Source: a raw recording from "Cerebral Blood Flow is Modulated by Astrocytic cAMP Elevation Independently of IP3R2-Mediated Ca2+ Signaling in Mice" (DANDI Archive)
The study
Astrocytes wrap the brain's blood vessels. The authors ask whether raising astrocyte cAMP changes vessel diameter, and whether that needs calcium release through IP3 receptor type 2. In test mice, cortical astrocytes carry bPAC, a bacterial enzyme that makes cAMP under blue light.

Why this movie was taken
It is one of many recordings, from the comparison group for the bPAC mice; what the controls express instead of bPAC is not stated. Female C57BL/6j mouse, 10 weeks, ketamine-xylazine anaesthesia; somatosensory cortex from above, one-photon macroscope. A red astrocyte calcium indicator brightens as calcium rises; vessels are dark and single cells are not resolved. Left: fluorescence, fixed contrast. Right: smoothed change from the first 14 s (mid-grey none, white brighter, black dimmer; -20% to +20%). The clip is an excerpt, 0 to 89.4 s, 150 frames about 0.6 s apart, each averaging 3 raw frames. Blue light is on from 14.2 to 14.4 s; an even flash then is light leaking into the camera. Blood volume, movement and bleaching also alter brightness; motion and bleaching are uncorrected. Scale not recorded.

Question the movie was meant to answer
In a control mouse, does the astrocyte calcium signal or the look of the vessels change after a brief blue-light pulse, and if so when and where?

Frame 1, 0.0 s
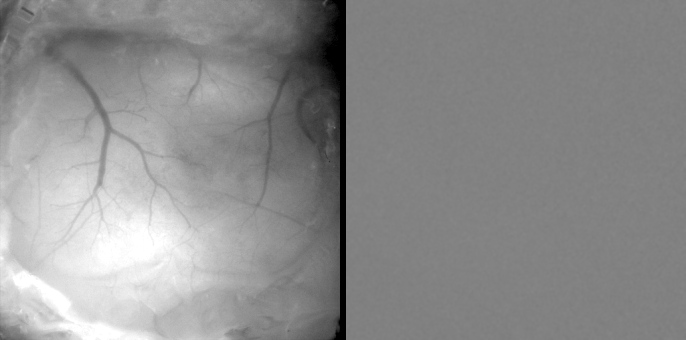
Astrocytes fill this patch of somatosensory cortex and press their endfeet against its blood vessels, so they sit between neurons and vessel walls. Their resting calcium gives the indicator a diffuse glow that pools many cells, while haemoglobin absorbs light and makes the surface vessels dark. The larger trunks taper away from a broad dark channel along one edge of the window, so they are probably veins draining toward a sinus, though no flow is visible to confirm it.

From other work, astrocytes release stored calcium largely through IP3 receptor type 2, and calcium and cAMP have both been proposed to influence vessel tone. In test mice, blue light would make bPAC produce cAMP. This mouse belongs to the comparison group, so the coming pulse asks what light, anaesthetised cortex and recording drift do without that enzyme.

At present the tissue is at rest before the pulse. The change map is evenly mid-grey, including in the close-up, so no region of astrocytes departs clearly from its average over the first 14 s, and no vessel stands out as widening or narrowing. The uneven brightness across the cortex probably reflects indicator expression, illumination and window clarity as well as calcium, so it cannot be read as a calcium map.

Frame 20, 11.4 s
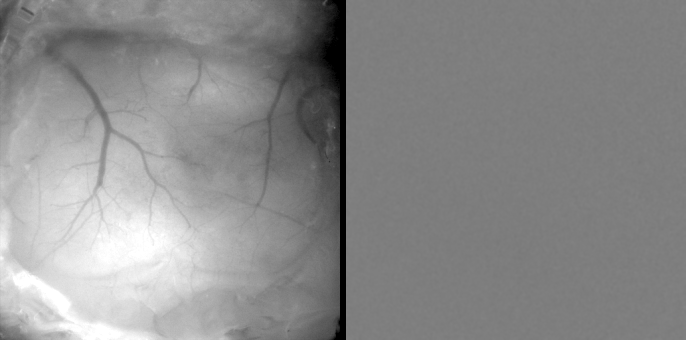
The astrocyte network stays at rest through these 11 s before the pulse. The change map remains almost uniformly mid-grey, with no patch brightening and no front travelling across the cortex, so no calcium rise large or synchronous enough to survive pooling over many cells is seen. Small calcium events in single astrocytes or endfeet could still be occurring and averaging out. In other work, anaesthesia dampens astrocyte calcium signals (PMC8172593), which probably contributes to this quiet.

The map does darken very slightly and evenly, by about 0.6% over these seconds. A uniform slide like that fits indicator bleaching better than calcium falling in every astrocyte at once, though a slow change in blood volume could add to it.

The veins and their fine branches keep the same course and apparent width, so vessel tone looks steady at this resolution. This gives a nearly stable baseline for the coming light pulse.

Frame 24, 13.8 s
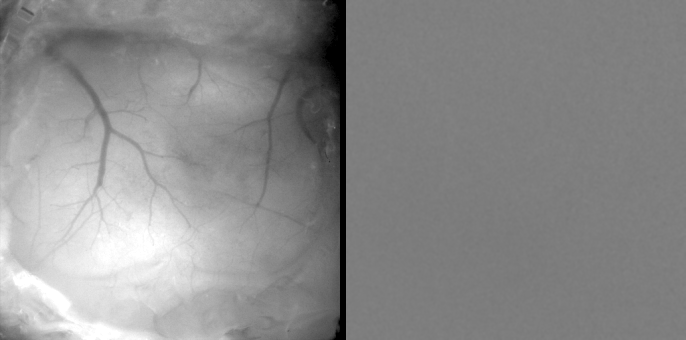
The astrocytes and vessels do not visibly change in these last seconds before the blue light. The change map stays mid-grey to within about a percent, and its faint shade differences come and go between neighbouring frames with no patch growing or spreading, so they don't count as calcium events. These 2.4 s are too short to add to the darkening noted before, but over the whole baseline it is a steady slide of roughly 0.7% per 10 s, clear of a flicker of about 0.1%. The pooled signal therefore enters the pulse already drifting slowly down, probably through bleaching.

The veins and their branches also keep their width and contrast. The cortex enters the pulse without a pooled calcium rise or vessel change already under way. A later change of several percent would stand out if it came quickly, whereas a slow dimming must first be compared with this drift. Timing alone would not show that light caused a change, and responses confined to a few astrocytes could still be missed.

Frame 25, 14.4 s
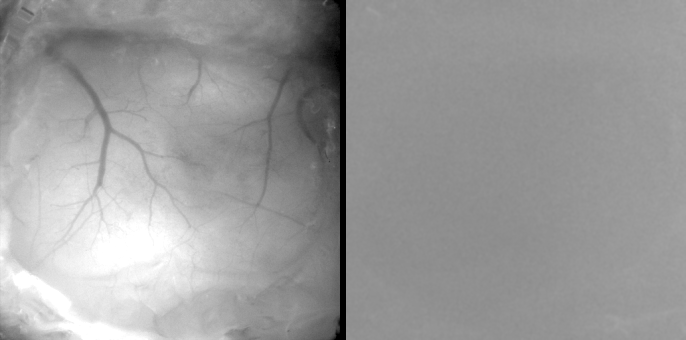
The astrocytes are now under the blue pulse, but this frame gives no evidence that their calcium has risen. The change map brightens by about 3 to 5% across the whole window within one frame, with no starting point or spreading front. It rises slightly more toward the dim margins than over the brightest cortex, because the added light varies much less across the window than the fluorescence does and so makes a larger fraction of a weak signal. Leaked blue light therefore explains it best. The added light is weaker over the largest vein, by about the same share as the fluorescence, so part of it has probably passed through blood and tissue, as scattered light or as fluorescence excited by the blue. Calcium released through IP3 receptors usually builds over longer and varies between regions, though a small rise could be hidden beneath the flash.

Some red calcium indicators also brighten directly under blue light, as R-GECO1 does while RCaMP does not (PMC3586699), and which indicator is used here is not stated. Leak should vanish when the light goes off, whereas an indicator effect or calcium signal could outlast it.

The veins and their branches keep their width, so no vascular response is visible, although this is too early to exclude a slower one.

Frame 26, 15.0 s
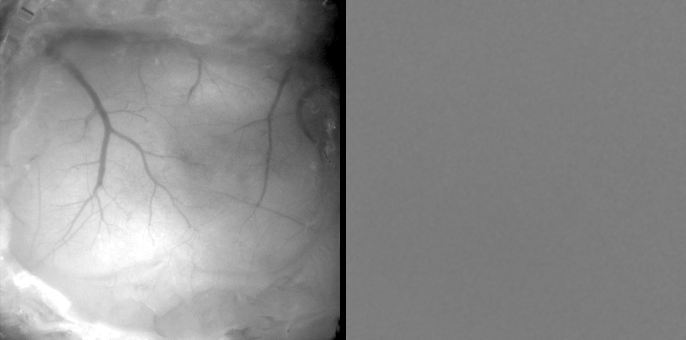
The astrocytes come out of the blue pulse with their pooled calcium signal back at its resting level. The change map falls from about +3 to +5% to within about a percent of baseline across the whole window in one frame, and no patch stays bright, including along the veins. That supports the leaked-light reading: the extra signal ended with the light. Astrocyte calcium released from stores usually takes seconds to clear, so a sizeable release during the pulse should still show here. A lasting blue-light effect on the indicator is also unlikely, although one that decays in under half a second would look the same.

The veins and their branches keep their width and contrast. Less than a second has passed, and signalling through cAMP or calcium to vessel muscle would probably take seconds, so a delayed response in either astrocytes or vessels remains open.

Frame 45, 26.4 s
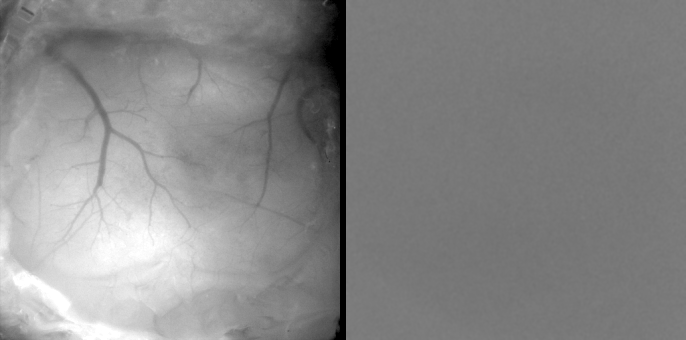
The astrocytes show no delayed calcium rise in the 12 s after the pulse. No patch brightens above its resting level and no front spreads, so the window in which a release from IP3-gated stores would usually appear passes without a pooled response, though events in single cells could still be missed.

Instead, the drift already present before the pulse carries on, taking the signal to about 1 to 1.5% below baseline and then levelling off from about 21 s. It is deepest around the fine ends of the largest vein and shallowest, under 1%, toward the margins. There is no step at the pulse. Indicator bleaching is the simplest explanation for the decline. A small rise in blood volume, with haemoglobin absorbing more light, or a slight fall in resting calcium could contribute, and one fluorescence channel cannot separate them.

The veins and their branches keep their width and contrast, so no vascular response is resolved. In other work, blue light alone dilated arterioles, but not veins, in ketamine-xylazine-anaesthetised mice without any light-sensitive protein (PMC5290324). Unchanged veins therefore do not rule out a small arteriole response below this resolution.

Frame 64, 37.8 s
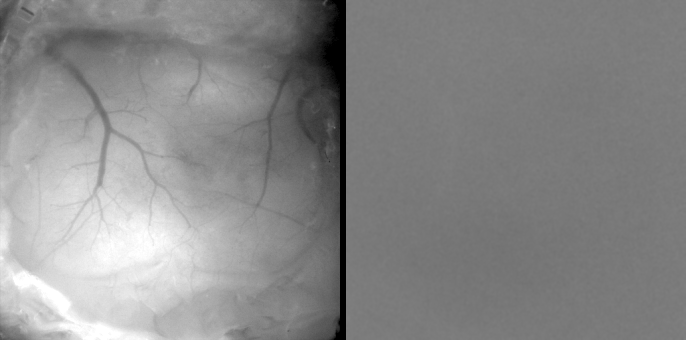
The astrocytes still show no pooled calcium response more than 23 s after the pulse. The map stays within about 1 to 2% of baseline, with no patch brightening strongly and no front crossing the cortex.

The slow dimming has paused. Cortex nearer the broad dark channel edges back toward baseline by a few tenths of a percent, while cortex around the fine ends of the largest vein keeps dimming slightly, so the two now differ by about 0.7%. This weakens my earlier preference for bleaching alone, because bleached indicator should not recover regionally, and other control recordings dim without a comparable pause. Slow shifts in blood volume, resting calcium or focus could add to it.

A very faint lighter trace follows the largest vein and its side branch from about 31 s to the end of this interval, only 0.2 to 0.3% lighter than the tissue beside it. Slightly less light-absorbing blood could lighten both vein and cortex together, though a small focus shift could do the same. The vein's width does not visibly change, so this is not evidence of constriction.

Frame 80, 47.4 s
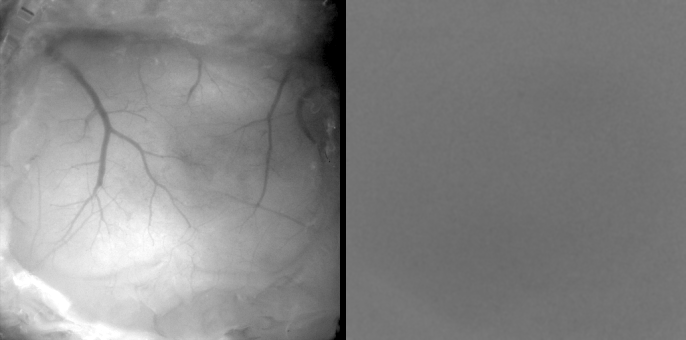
The astrocytes still show no calcium rise by 33 s after the pulse. Instead, their pooled signal sinks further, from about 1% below baseline to roughly 2 to 3%, gradually and mostly after 40 s. The dimming is broad, slightly deeper over central cortex and cortex far from the dark channel, and weaker at the window margins.

Cortex near the channel dims again too, so its apparent recovery in my last note did not last. Bleaching alone fits poorly with a decline that nearly stalled and then resumed, since under steady light it should be smooth and usually slows. A slow rise in capillary and small-vessel blood volume, with more absorption by haemoglobin, or a fall in resting astrocyte calcium probably adds to it. Drifting illumination or focus could too.

The veins keep their width, and the faint trace along the largest one is gone. With no step or onset tied to the pulse, nothing here links the dimming to blue light.

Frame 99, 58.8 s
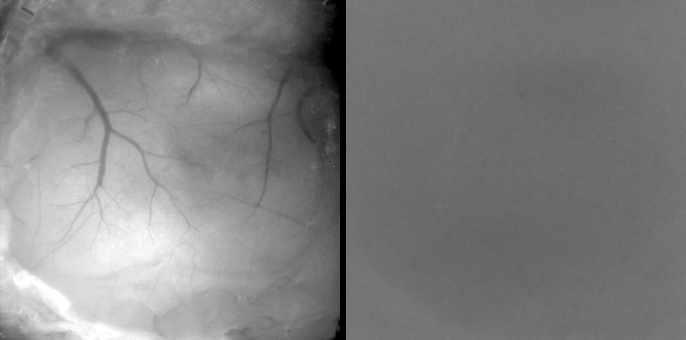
The astrocytes still show no calcium rise 44 s after the pulse. Their pooled signal keeps sinking slowly, from about 2 to 3% below baseline to about 3 to 4%, without a step or travelling front.

The decline now has clearer geography. It is strongest in cortex around the fine ends of the largest vein and, in the last few seconds, in a patch near the dark channel between the short vein and the neighbouring trunk. My earlier description of deeper dimming mainly far from the channel is therefore too simple. Both patches lie over bright cortex, and across the window the loss of light closely follows how bright the tissue was at rest. Tissue beyond the window edge dims less, even where it is bright, so a uniform lamp drift is unlikely to explain everything. Bleaching of indicator-rich cortex fits this pattern best, though local blood volume, resting calcium or a small focus shift could add to it.

The veins keep their width. From about 55 s the faint lighter trace along the largest vein and its side branch begins to return, about 0.2% above the tissue beside it. More blood in unresolved capillaries is possible, but the slow onset gives no reason to attribute it to blue light.

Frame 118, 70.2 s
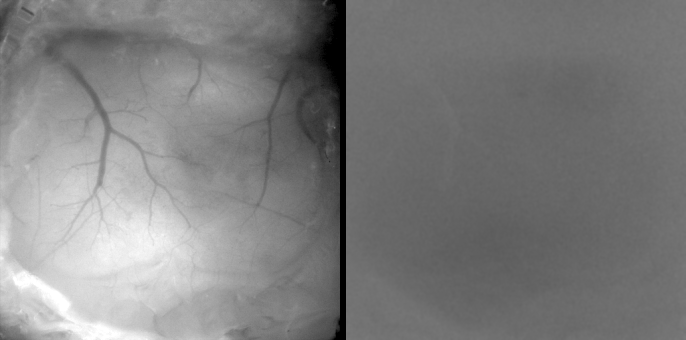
The astrocytes still show no calcium rise 56 s after the pulse. Their pooled signal dims slightly further, to about 4 to 5% below baseline in the two patches noted before, around the fine ends of the largest vein and near the dark channel. Both patches deepen where they were rather than spreading, which fits slow local loss of signal better than a calcium wave.

The trunk of the largest vein and its side branch now stand out as a faint lighter trace, present throughout from about 61 s and flickering in strength, about 0.3 to 0.5% lighter than the tissue beside it. Smaller veins show the same change more weakly. Its return along the same vessels makes the trace I called gone more credible. The trace is still below baseline, so the vein has dimmed less than the tissue. A steady background of light that does not bleach would do this by itself, because it makes up more of the signal where blood absorbs the fluorescence, and it would account for about this much. Less light-absorbing, better oxygenated venous blood, slight narrowing or a focus shift could add to it. The vein's width does not visibly change, and the late, gradual appearance gives no link to blue light.

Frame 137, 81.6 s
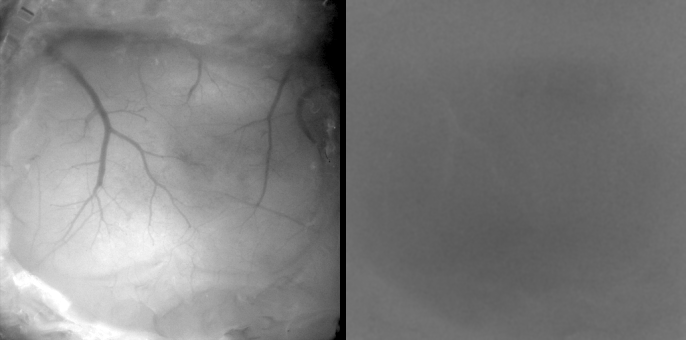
The astrocytes still show no calcium rise 67 s after the pulse. Their pooled signal dims a little further, by about half a percent over these 11 s, to about 4.5% below baseline near the dark channel and over central cortex and nearly 6% around the fine ends of the largest vein. The decline slows toward the end of the interval.

The lighter trace along the largest vein and its side branch persists throughout, now about 0.5% lighter than the tissue beside it. It fills the vein and its fork without a comparable dark partner edge, which argues against sideways movement. The other veins show it too, about half as strongly, as expected if they are thinner and darken the tissue less. That shared pattern favours a steady background light diluting the dimming over every vein, and such a background would be enough to give a trace of this size. Venous blood that absorbs less light, because it is better oxygenated, or a small focus shift remains possible.

No vein visibly changes width. The largest may look about 1 to 2% narrower than at the start, but this has built up gradually with no step at the pulse, and focus could produce it. Nothing here gives reason to credit blue light.

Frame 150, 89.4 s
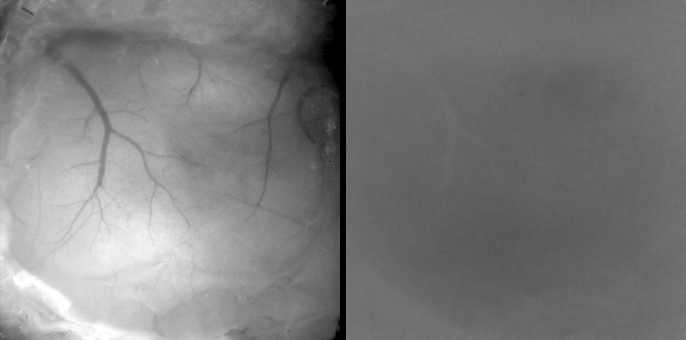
The astrocytes end the recording without a pooled calcium rise, 75 s after the pulse. Their signal holds at about 4.5% below baseline over most of the cortex and nearly 6% around the fine ends of the largest vein, and differences between moments are little larger than the flicker, so the dimming has almost levelled off. The lighter trace along the largest vein and its side branch also persists, varying in strength, and smaller veins share it more faintly. Its size needs nothing more than background light diluting the dimming where blood absorbs most, although better oxygenated blood, slight narrowing or a focus shift cannot be excluded. No vein visibly changes width.

For this control mouse, then, the only change locked to the pulse is the flash that ended with the light. The slow dimming began before the pulse, follows indicator-rich cortex and resembles that of other control recordings, so bleaching probably dominates, with some drift in blood volume, resting calcium or focus under anaesthesia. Without a recording lacking the pulse, a weak, delayed effect of light cannot be excluded. Blue light alone has dilated arterioles under this anaesthetic in other work (PMC5290324), and neither small arterioles nor single astrocytes are resolved here. Similar slow drift in bPAC mice should not be credited to cAMP without this comparison.

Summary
Astrocytes fill this patch of cortex and wrap its vessels with endfeet. Their calcium sets the indicator's glow, pooled over many cells, while haemoglobin makes the veins dark by absorbing light. In bPAC mice, blue light would raise astrocyte cAMP; this mouse belongs to the comparison group.

From 0 to 13.8 s the astrocytes rested, with the change map within about a percent of baseline but already sliding by about 0.7% per 10 s. At 14.4 s the whole window brightened by 3 to 5% at once, then returned to its resting level by 15.0 s, as leaked light would. No patch brightened and no calcium wave followed.

The slide continued to about 1% below baseline, paused from about 21 to 39 s, then resumed, reaching 3 to 4% by 58.8 s and about 4.5% at the end, nearly 6% in the deepest patch. Late on, the veins dimmed less than their surroundings. Bleaching probably dominates, because the dimming began before the pulse, follows indicator-rich cortex and resembles other control recordings. Blood volume, resting calcium or focus may add to it, especially around the pause. No vein visibly changed width.

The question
The movie answers partly. It shows no pooled astrocyte calcium rise locked to the pulse: the frame at 14.4 s has a near-even flash with no origin or front, and by 15.0 s it has gone. A bPAC mouse in the same dataset, given a longer 1 s pulse, brightens by about 50% within a few seconds, so a response of that kind would have been obvious here. The frames at 37.8, 58.8 and 89.4 s show only slow dimming, strongest around the fine ends of the largest vein and later also near the dark channel. No vein visibly changes width, although the largest becomes a faint lighter trace, briefly at about 31 to 39 s and lastingly from about 61 s.

One pulse without a light-free recording cannot exclude a weak, delayed effect of light. Single-cell events, a small rise hidden under the flash, and small arteriole changes would also be missed. The last matters because blue light alone can dilate arterioles in ketamine-xylazine-anaesthetised mice (PMC5290324).

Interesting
1. The largest vein and its side branch dim less than nearby tissue, lastingly from about 61 s, and thinner veins do so more weakly. I am sure of the trace. Steady background light diluting the dimming over dark vessels is enough to explain its late size, but not why it appeared at 31 to 39 s and vanished by 44 to 48 s. Better oxygenated venous blood, slight narrowing or focus shift could add those changes. Multi-wavelength reflectance imaging with vessel-diameter measurements would test this.

2. Two patches dim most and deepen in place. Both lie over bright cortex, and the same mouse's other recording shows nearly the same pattern, so faster loss of light from indicator-rich cortex by bleaching is the likeliest cause. Local blood volume or falling resting calcium could contribute. A calcium-insensitive red fluorophore in astrocytes, imaged with and without the pulse, would help separate these.

3. The dimming pauses from about 21 to 39 s and then resumes. Other control recordings, including one from this mouse with a longer pulse, show no comparable pause, so it is unlikely to be a regular response to blue light. Drifting anaesthetic depth could produce it through blood flow or resting calcium; this is a guess, and lamp or focus drift could contribute. Longer recordings with EEG, breathing and blood pressure, repeated in awake mice, would test it.

